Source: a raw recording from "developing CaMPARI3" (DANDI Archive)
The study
CaMPARI is a fluorescent calcium sensor that violet light converts permanently from green to red while calcium is high. Its fluorescence also dims reversibly on binding calcium, the opposite sign to GCaMP. To develop CaMPARI3, the authors expressed CaMPARI1 and candidate variants in mice with viral vectors and compared them by two-photon imaging.

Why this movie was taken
It is one of many recordings for that comparison. It shows primary visual cortex of a living mouse (AAV CaMPARI 1 C8, P60) with CaMPARI1 from local AAV injection, after photoconversion, excited at 950 nm. Stimuli, depth and scale are not recorded. Left: fluorescence, darker when calcium rises. Right: the same area, fall below each pixel's 85th percentile in noise units, 1 black to 12 white. Noise gives faint mottle; movement, bleaching, stray light or vessel shadows can also show. Raw frames 2602-3801 of 9640, 8 averaged per frame (about 0.27 s apart), 0 to 39.73 s; central 492x492 px; smoothed in time and space; no motion or bleaching correction stated. The excerpt was placed using the authors' traces, so it is not a random sample, and it may be uneventful.

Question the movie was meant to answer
Does CaMPARI1 fluorescence change over time in this field, and if so where and when?

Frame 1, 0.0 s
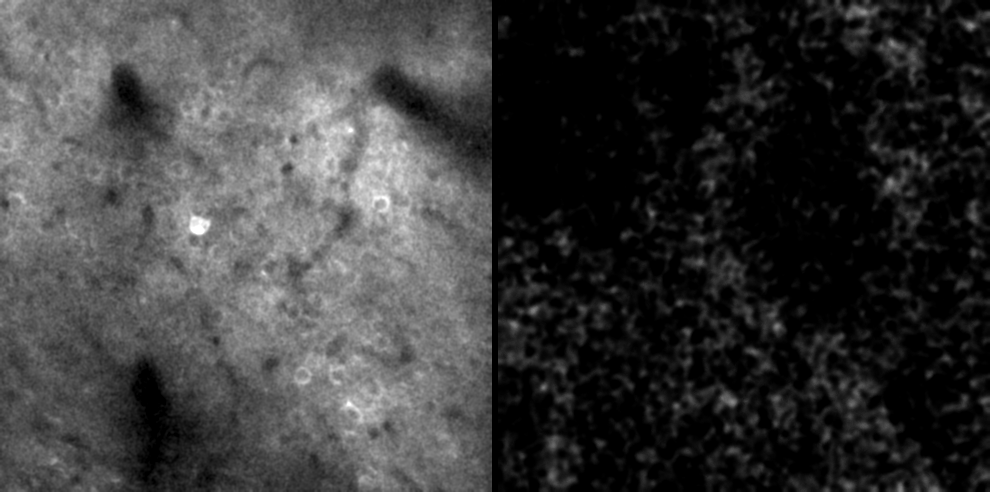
This is living visual cortex, where neurons infected by the AAV make CaMPARI1. Many cell bodies appear as rings, because the sensor fills the cytoplasm and is largely kept out of the nucleus. The glow between them is neuropil, the mesh of dendrites and axons too fine to resolve. Blood carries no sensor, so vessels or their shadows form the dark bars, blotches and thin branching line. One cell is bright and filled throughout, probably from heavy expression that has reached the nucleus, which can mark a stressed neuron.

When a cortical neuron fires, voltage-gated channels admit calcium, which is then pumped out or sequestered over roughly a second. In CaMPARI, calcium-loaded calmodulin grips its partner peptide and dims the fluorophore, so an active cell should darken and then recover. The recording asks whether this reversible dimming can be detected in single cells or in neuropil.

At the start, no neuron stands out as active. The drop map holds only weak mottle without clear soma shapes, and the bright and ring-shaped cells have no matching signal. The mottle is denser in some broad territories and nearly absent in others, which could reflect diffuse neuropil calcium, but slow drift in brightness or slight tissue movement is as likely. A quiet field does not prove silence, since sparse spikes may dim CaMPARI1 too little to see.

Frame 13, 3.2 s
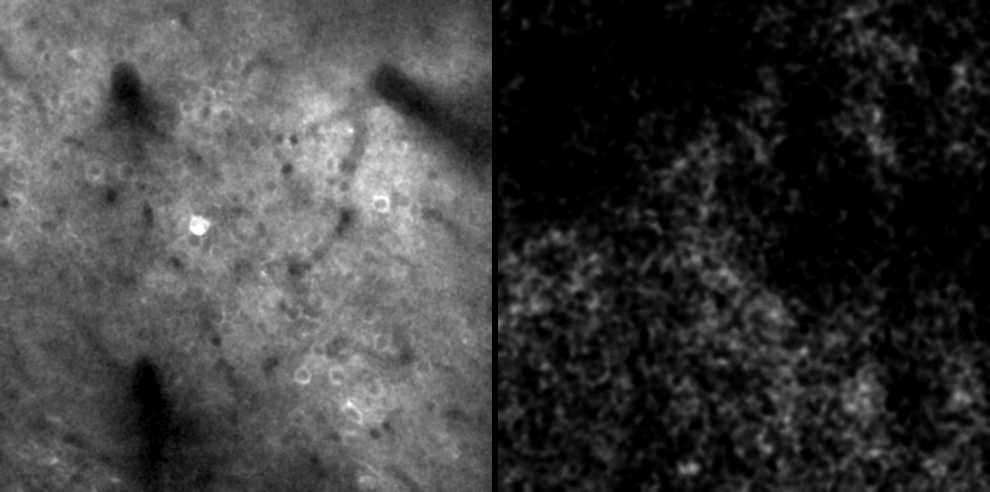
The tissue-wide dimming waxes and wanes over these three seconds, and one cell-sized site starts to dim on its own. The broad signal thickens slightly by about 1 s, thins near 2 s, then returns somewhat stronger by 3.2 s, mainly across the lower half and the middle of the field. It spans cell bodies and neuropil alike, without soma outlines. Shared synaptic input could raise calcium in many fine dendrites and axons together and dim CaMPARI1 this diffusely, but so could a small loss of light.

The local site lies near the bottom, just right of the lower vessel shadow, over a faint dark-centred profile. Its CaMPARI1 begins to fall at about 2.7 s and is roughly 5% below its surroundings by 3.2 s, as calcium entry in one neuron would do. A fainter patch beside a ring in the lower right cluster also starts to dim. Neither has recovered yet, so a lasting brightness change is not excluded. The ring-shaped neurons stay in place and their rims keep their contrast within noise, so displaced tissue is not the obvious cause.

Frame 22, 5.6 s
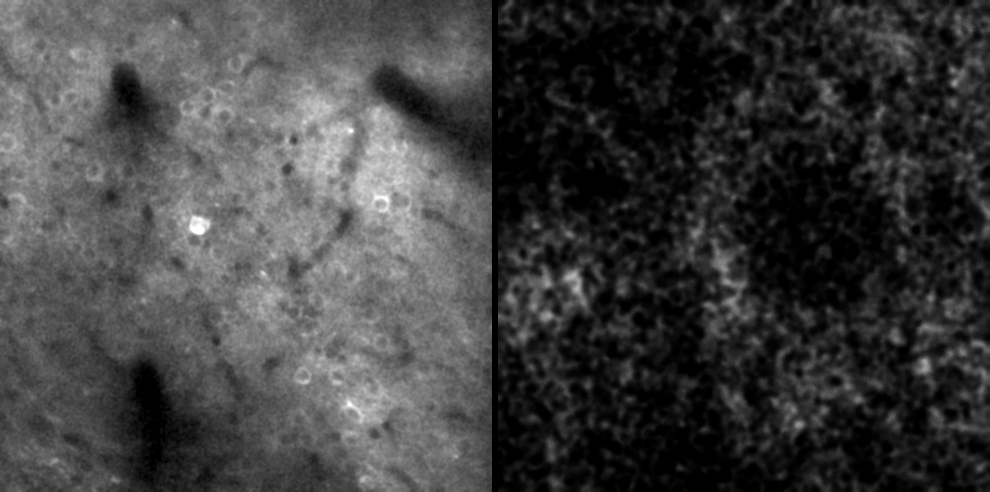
One small neuron-like site now completes a dim-and-recover cycle while the tissue-wide dimming peaks near 4 s and redistributes. The site near the bottom, right of the lower vessel shadow, reaches its deepest drop at 3.5 to 3.7 s, about 6% beyond its surroundings, then brightens gradually and is nearly back by 5.6 s. A fast fall and slower return, confined to one soma-sized place, fit a calcium rise that pumps then clear, and CaMPARI1 itself releases calcium slowly. Meanwhile the broad dimming thins in the lower right and weak mottle enters the previously empty upper left.

Other sites are weaker. The bright, filled neuron dims from about 3.7 s, most at 4.0 to 4.3 s, and fades after 5 s. The drop is small relative to its brightness, so it is a tentative calcium signal. A patch beside a ring in the lower right cluster dims for about two seconds and fades by 5.3 s. Toward the left side, a spot builds from about 3.5 s and stays about 4 to 5% below its surroundings. The rings neither move nor change contrast beyond noise, so displacement is not shown, though none of these single events proves firing.

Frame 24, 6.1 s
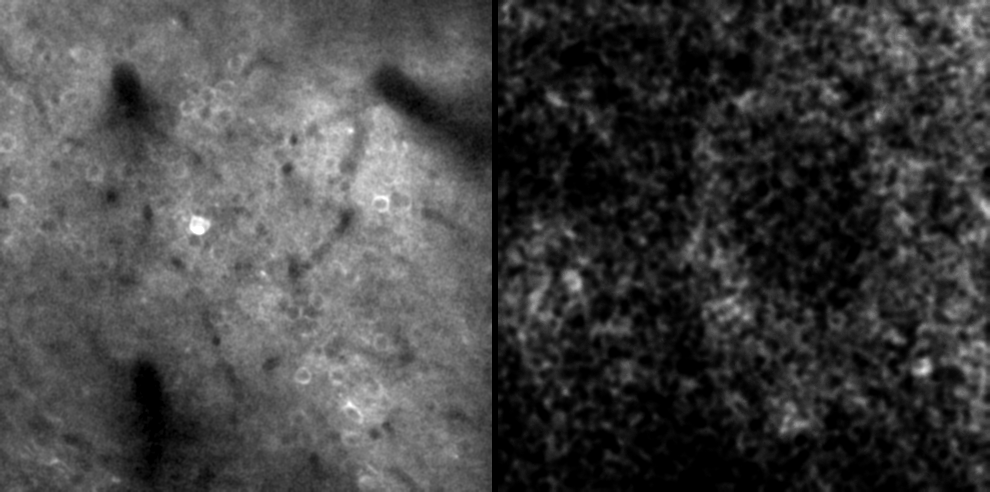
The dimming shifts toward the upper right and right margin over this half second while the bottom of the field stays quiet or thins, so the cortex is not darkening as one unit. The change builds gradually across neuropil, including the dimmer but clearly labelled tissue beyond the large upper right vessel, so calcium there could contribute. The interior of that vessel darkens too, although its blood carries no sensor. Light reaching it from labelled tissue above and below the focal plane may be falling, or the blood may be absorbing more of it. Neuropil calcium therefore need not be the whole explanation.

Two compact, roughly soma-sized spots stand out. The one right of the lower right cluster overlies a faint, dark-centred cell profile and reaches about 6% below its surroundings at 6.1 s, after starting near 5.3 s, so it may be a neuron admitting calcium. The one toward the left side persists at about 4% without a clear ring. The cell near the bottom has finished recovering, and the bright, filled neuron shows no renewed drop.

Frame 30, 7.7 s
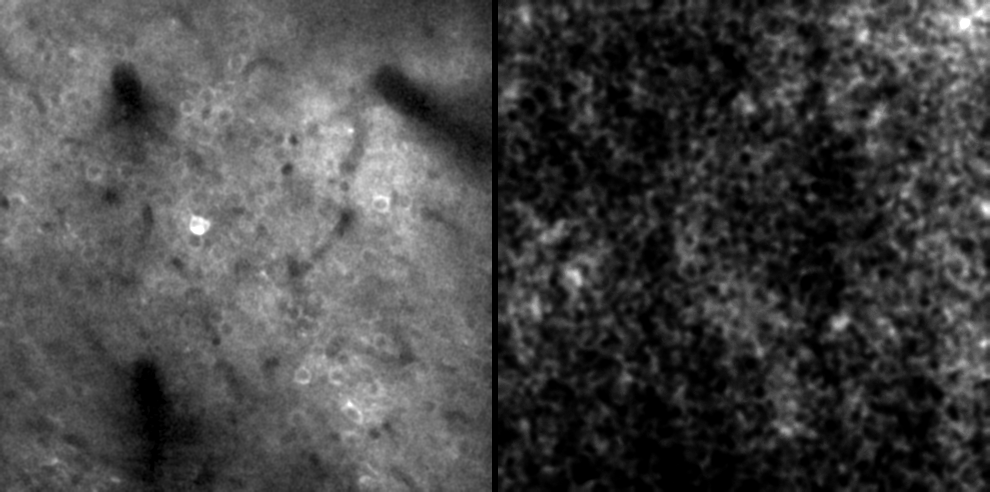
The diffuse dimming spreads and deepens: it strengthens most in the upper right and gradually fills parts of the quiet centre and upper left. Tissue beyond the large vessel carries enough CaMPARI1 to report neuropil calcium, so its strong drop could be synaptic. But the vessel's own interior darkens in step, which suggests that light is also being lost in and around the vessel, perhaps by absorption in blood. The cells stay in place, and their rings show no consistent loss of contrast that would point to a change in depth.

The compact spots follow separate courses. The one right of the lower right cluster fades mostly by 7.2 s, so its drop lasted only about a second and a half, a plausible brief calcium rise. The left-side spot persists throughout and deepens slightly, rather long for one transient. A new soma-sized spot emerges around 6.9 s above the lower right cluster and reaches about 5% below its surroundings by 7.7 s. It is a good local candidate, possibly a dim neuron admitting calcium, although no distinct ring marks a cell beneath it.

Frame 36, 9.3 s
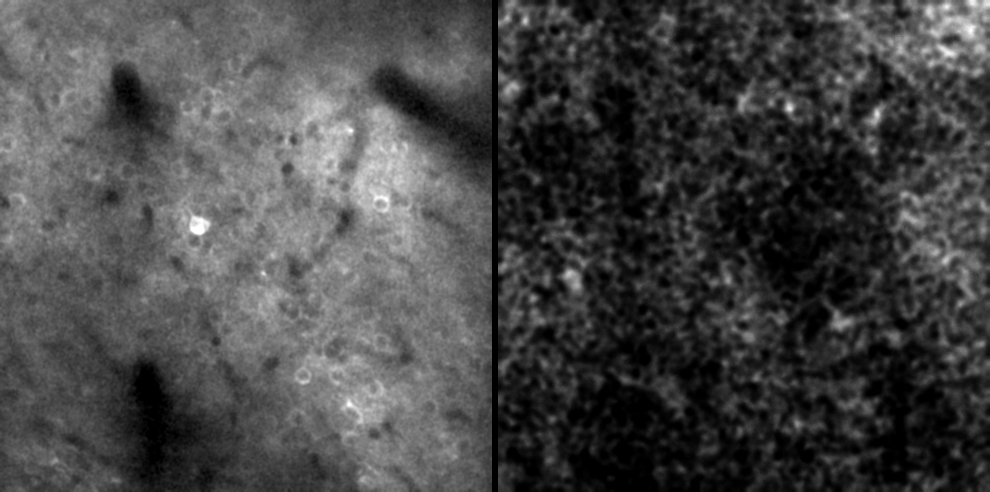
Two small sites behave like individual cells with raised calcium, though neither case is proven. The left-side spot becomes compact and round around 8.3 to 8.5 s, about 6% below its surroundings, then weakens slightly but is still clearly dim at 9.3 s. The spot above the lower right cluster holds about 5% from 7.5 to 9.3 s, though its outline becomes less regular by the end and merges with thin, branching edges. Repeated spiking could keep calcium high and CaMPARI1 dim for seconds, longer than after one brief burst, and slow calcium release by the sensor would prolong either case. Neither site has a distinct ring beneath it, so local neuropil is also possible.

A weaker patch near the ring-shaped neurons right of the upper left vessel deepens until about 8.5 to 8.8 s, then weakens, with another spot appearing beside it. Meanwhile diffuse dimming reaches its maximum in the upper right and along the right side, where it is two to four times deeper than in the lower right cluster. Such regional differences argue against one uniform light loss. The interior of the large vessel still darkens too, so local absorption by blood may add to any neuropil calcium.

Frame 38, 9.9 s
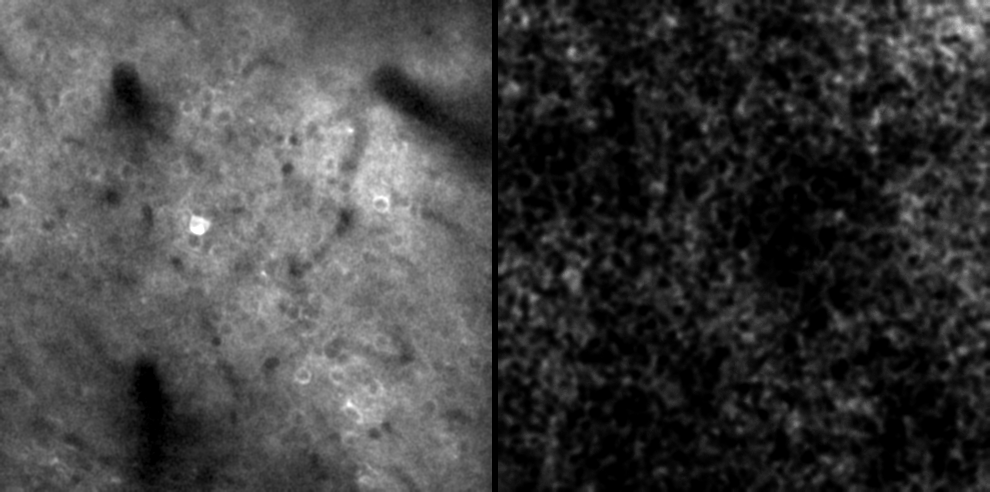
CaMPARI1 fluorescence recovers across much of the cortex, slightly by 9.6 s and more strongly by 9.9 s, so the dimming lifts from the right side, the centre and the patches near the large vessel almost together. Falling calcium would restore brightness in this way as pumps clear it from neuropil. But recovery this broad, crossing many unrelated cells at once and the interior of the large vessel as well, fits a return of light after reduced absorption by blood at least as well. The upper right corner, beyond the large vessel, had dimmed most and so stays the most dimmed as everything brightens.

The spot above the lower right cluster recovers with the field, losing its shape on the way, which weakens the case for a separately firing neuron. The left-side spot is weaker but still visible, about 4% below its surroundings. Its persistence while the neighbouring tissue brightens makes it more distinctive, though so slow a course could be local neuropil as easily as a soma. The bright, filled neuron and the clear rings show no matching soma-shaped dimming.

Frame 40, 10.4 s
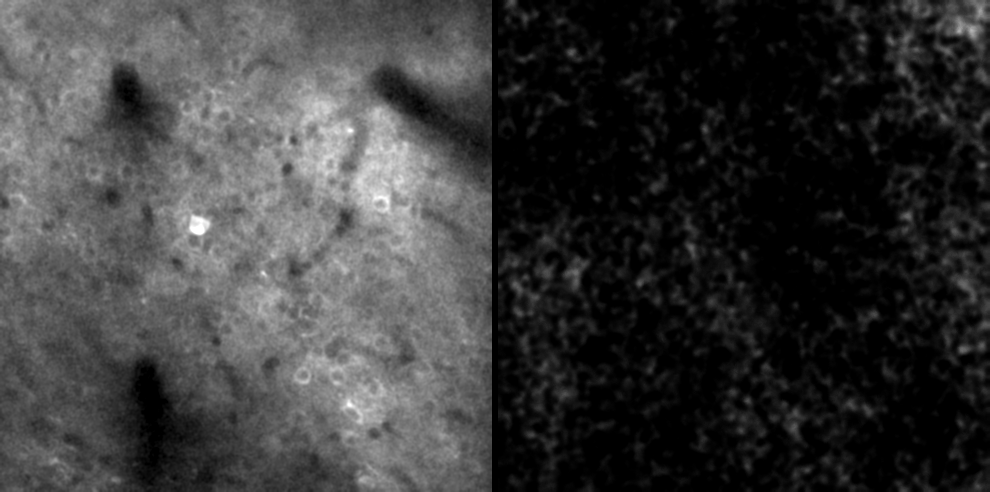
The cortex keeps brightening back toward its baseline, and the recovery is clearly uneven. Dimming thins steadily through 10.1 s and by 10.4 s has almost gone from the upper left, upper middle and the tissue right of centre, while weak mottle remains in the lower left, beside the lower right cluster and along the right margin. The right side had therefore only partly recovered at 9.9 s.

Calcium clearance from neuropil after shared input could take this long, particularly with a sensor that releases calcium slowly, and temporal smoothing would stretch a faster return. But the recovery crosses somata, neuropil and the interior of the large vessel alike. The most persistent dimming is in the labelled tissue beyond that vessel, which had also dimmed most. Returning light after a change in blood absorption therefore remains at least as likely as calcium, and the two may be combined.

The left-side spot also weakens with the field, yet it remains about 3 to 4% below its surroundings, so part of its drop is local. No ring-shaped neuron, nor the bright, filled one, dims on its own.

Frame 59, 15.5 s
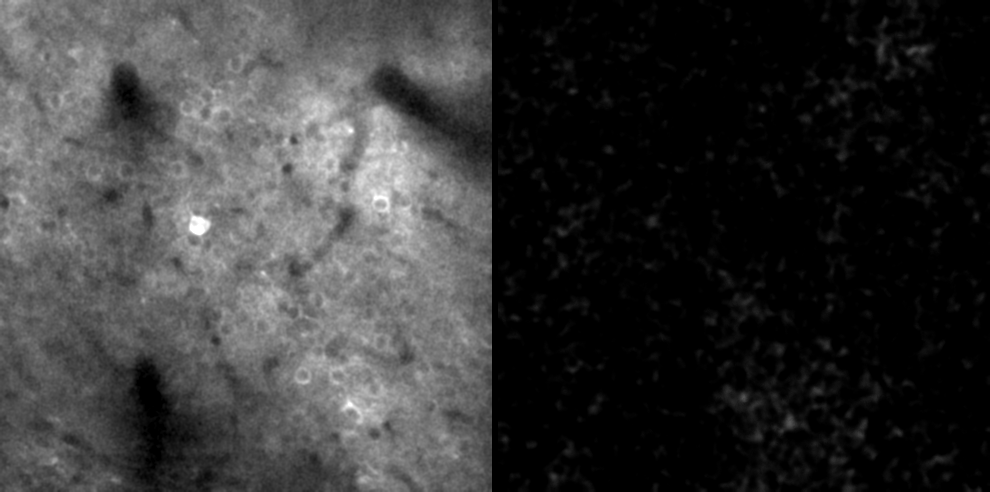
The cortex finishes returning to its brighter, low-calcium-like baseline, and no neuron fires detectably. Recovery is fast at first: most of the remaining dimming lifts by 11.2 s, and by 12.0 s the upper and right-hand tissue is almost clear, including the corner beyond the large vessel and the vessel's interior. Because the blood-filled vessel brightens along with labelled neuropil, a shared return of light explains part of the episode that calcium clearance alone would not. The left-side spot lasts until about 11.2 s and reaches baseline by 12 s. It had stayed 3 to 6% below its surroundings for some seven seconds, so a local slow calcium rise, in a dim cell or in neuropil, remains possible there.

What remains is a broad, faint patch over and around the lower right cluster, present from 11.2 to 15.5 s. Neuropil there could hold modestly raised calcium, but no soma within it dims distinctly. Weak mottle returns to the upper right and right margin by 13.9 s, changing place afterwards. The ring-shaped neurons stay in place, with no change in their contrast beyond noise, so nothing here shows the tissue moving.

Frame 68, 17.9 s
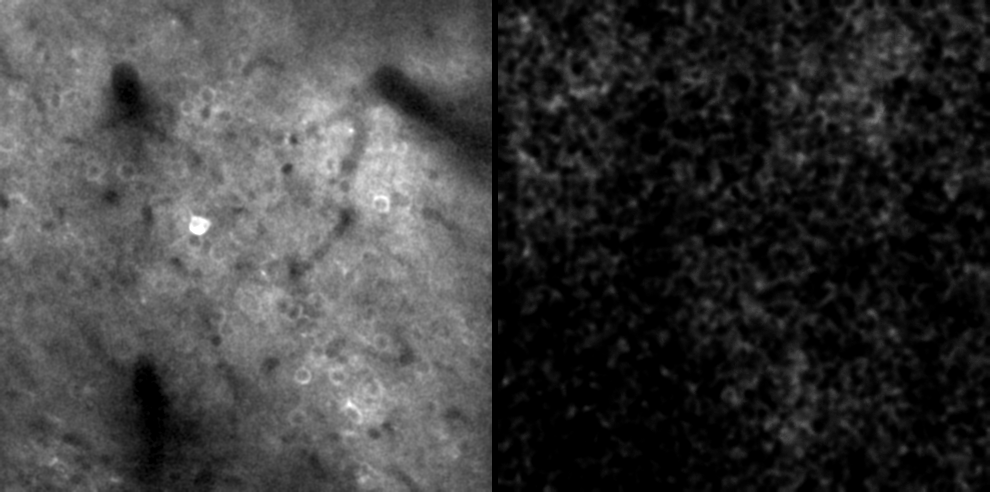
The cortex changes abruptly after a long lull, dimming across most of the field within about a second. Until 17.1 s the only lasting feature is the faint patch around the lower right cluster, with a slight return of mottle in the upper left. By 17.6 s, dimming has appeared nearly everywhere, and it strengthens by 17.9 s, most in the upper left and upper right and least in the lower left. This is faster and broader than the slow waxing seen before.

Synchronous input, from a stimulus or a change in arousal, could raise neuropil calcium this quickly and dim CaMPARI1 together. But the interior of the large vessel is not spared: it loses a larger share of its little light than the neighbouring tissue, which a neuronal sensor alone does not explain. Absorption by blood is an alternative. In mouse visual cortex, two-photon signals from calcium-insensitive GFP also fall after visual stimulation as vessels dilate (PMC12119086). The bright ring-shaped neuron near that vessel dims only in step with its surroundings, and the bright, filled neuron makes no soma-shaped drop. So a field-wide event is visible, but its cause is unresolved.

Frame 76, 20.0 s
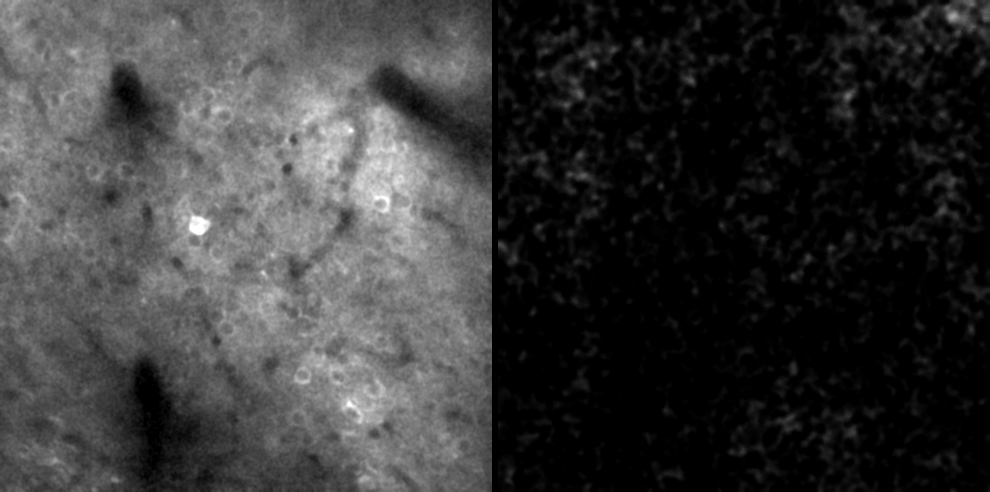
The cortex recovers from its abrupt field-wide dimming after about two seconds. CaMPARI1 stays dim through 18.1 to 19.2 s, thinning first in the lower right, then brightens quickly by 19.7 s and leaves the centre nearly clear at 20.0 s. Calcium clearance after a synchronous volley could follow this course. A field-wide light loss that then reverses could too, since the interior of the large vessel dims and recovers with the tissue. The ring-shaped neurons keep their positions and contrast through the event, so a change in depth is not needed to explain it. If arousal changed, neuropil calcium and blood flow could have shifted together, so the two causes are not exclusive.

Two patches outlast the general recovery, one beside the tip of the large vessel and one in tissue near the right margin. Both are irregular and lie close to vessels, so local absorption or lingering neuropil calcium is likelier than spiking somata. The upper right corner reaches its deepest dimming near 19 s, after most of the field has peaked, and is slow to clear.

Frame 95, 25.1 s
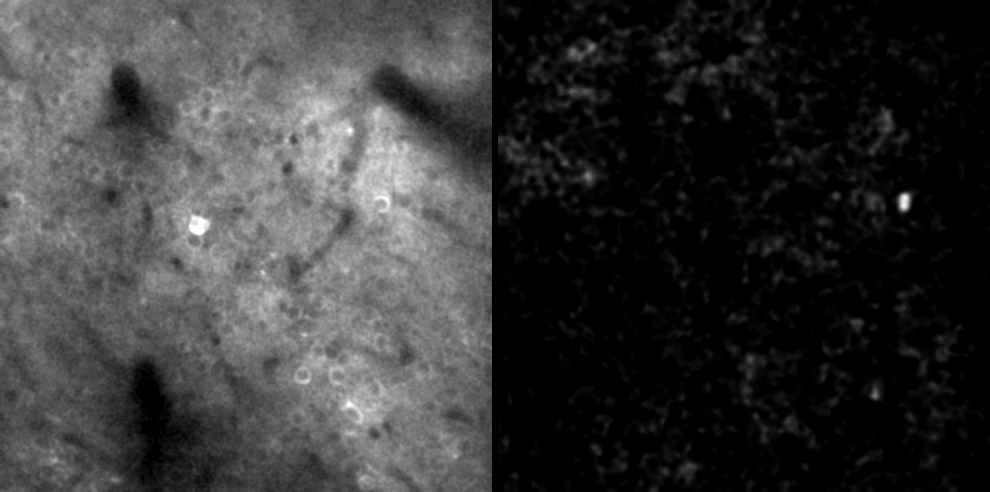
One neuron now gives the most convincing single-cell calcium signal so far: a compact, strong drop in CaMPARI1 appears by 25.1 s, absent at 24.3 s, just beside the bright ring-shaped neuron below the large vessel. It falls on that cell's fainter ring-shaped neighbour, whose outline was visible at 20.0 s and is now hard to make out because the cell itself has darkened to about 8% below its surroundings. A spike burst could admit calcium this quickly. A weaker spot falls on a ring-shaped cell in the lower right cluster, about 5% down, and a faint drop returns to the bottom site that dimmed near 3.7 s. The bright ring keeps pace with its neighbourhood, so the drops belong to particular cells. Recovery would strengthen the case for firing.

Earlier, diffuse dimming strengthens across the upper half by 21.6 s, then nearly clears by 24.3 s. A small site up and left of the upper left vessel, on the bright side of a faint cell profile, dims by about 6% at 22.1 s and fades more slowly, possibly another active cell. Mild, patchy dimming returns at 25.1 s but barely touches the upper right corner, so this onset is not one uniform loss of light.

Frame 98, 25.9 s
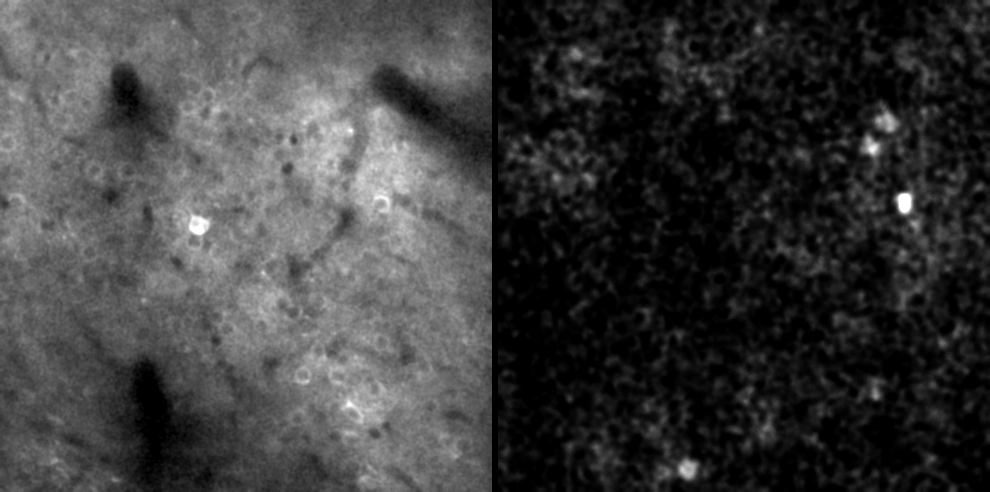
At least one neuron now probably holds raised calcium. The dimming on the faint neighbour of the bright ring deepens by 25.3 s and reaches about 12% below its surroundings by 25.9 s, with its edges fixed and the drop deepest at the soma's centre. Meanwhile the bright ring, the filled neuron and the vessel borders stay in place without matching drops, so local calcium entry is likelier than tissue displacement. There is no recovery yet, so calcium may still be entering faster than it is cleared.

Other sites join in a staggered order. Two adjoining soma-sized patches strengthen between that cell and the large vessel, the upper one first, and a rounder one builds near the bottom, right of the lower vessel shadow. That bottom site is the one that dimmed and recovered near 3.7 s. A repeat in the same place makes an active cell there more likely. Shared input could recruit separate neurons this way, although the two patches near the vessel have no distinct ring beneath them. The cell in the lower right cluster is deepest near 25.3 s and is already easing.

Diffuse dimming also spreads from 25.6 s and includes the upper right corner and the interior of the large vessel, so a loss of light probably contributes to this background, though not to the sharp cell-sized drop.

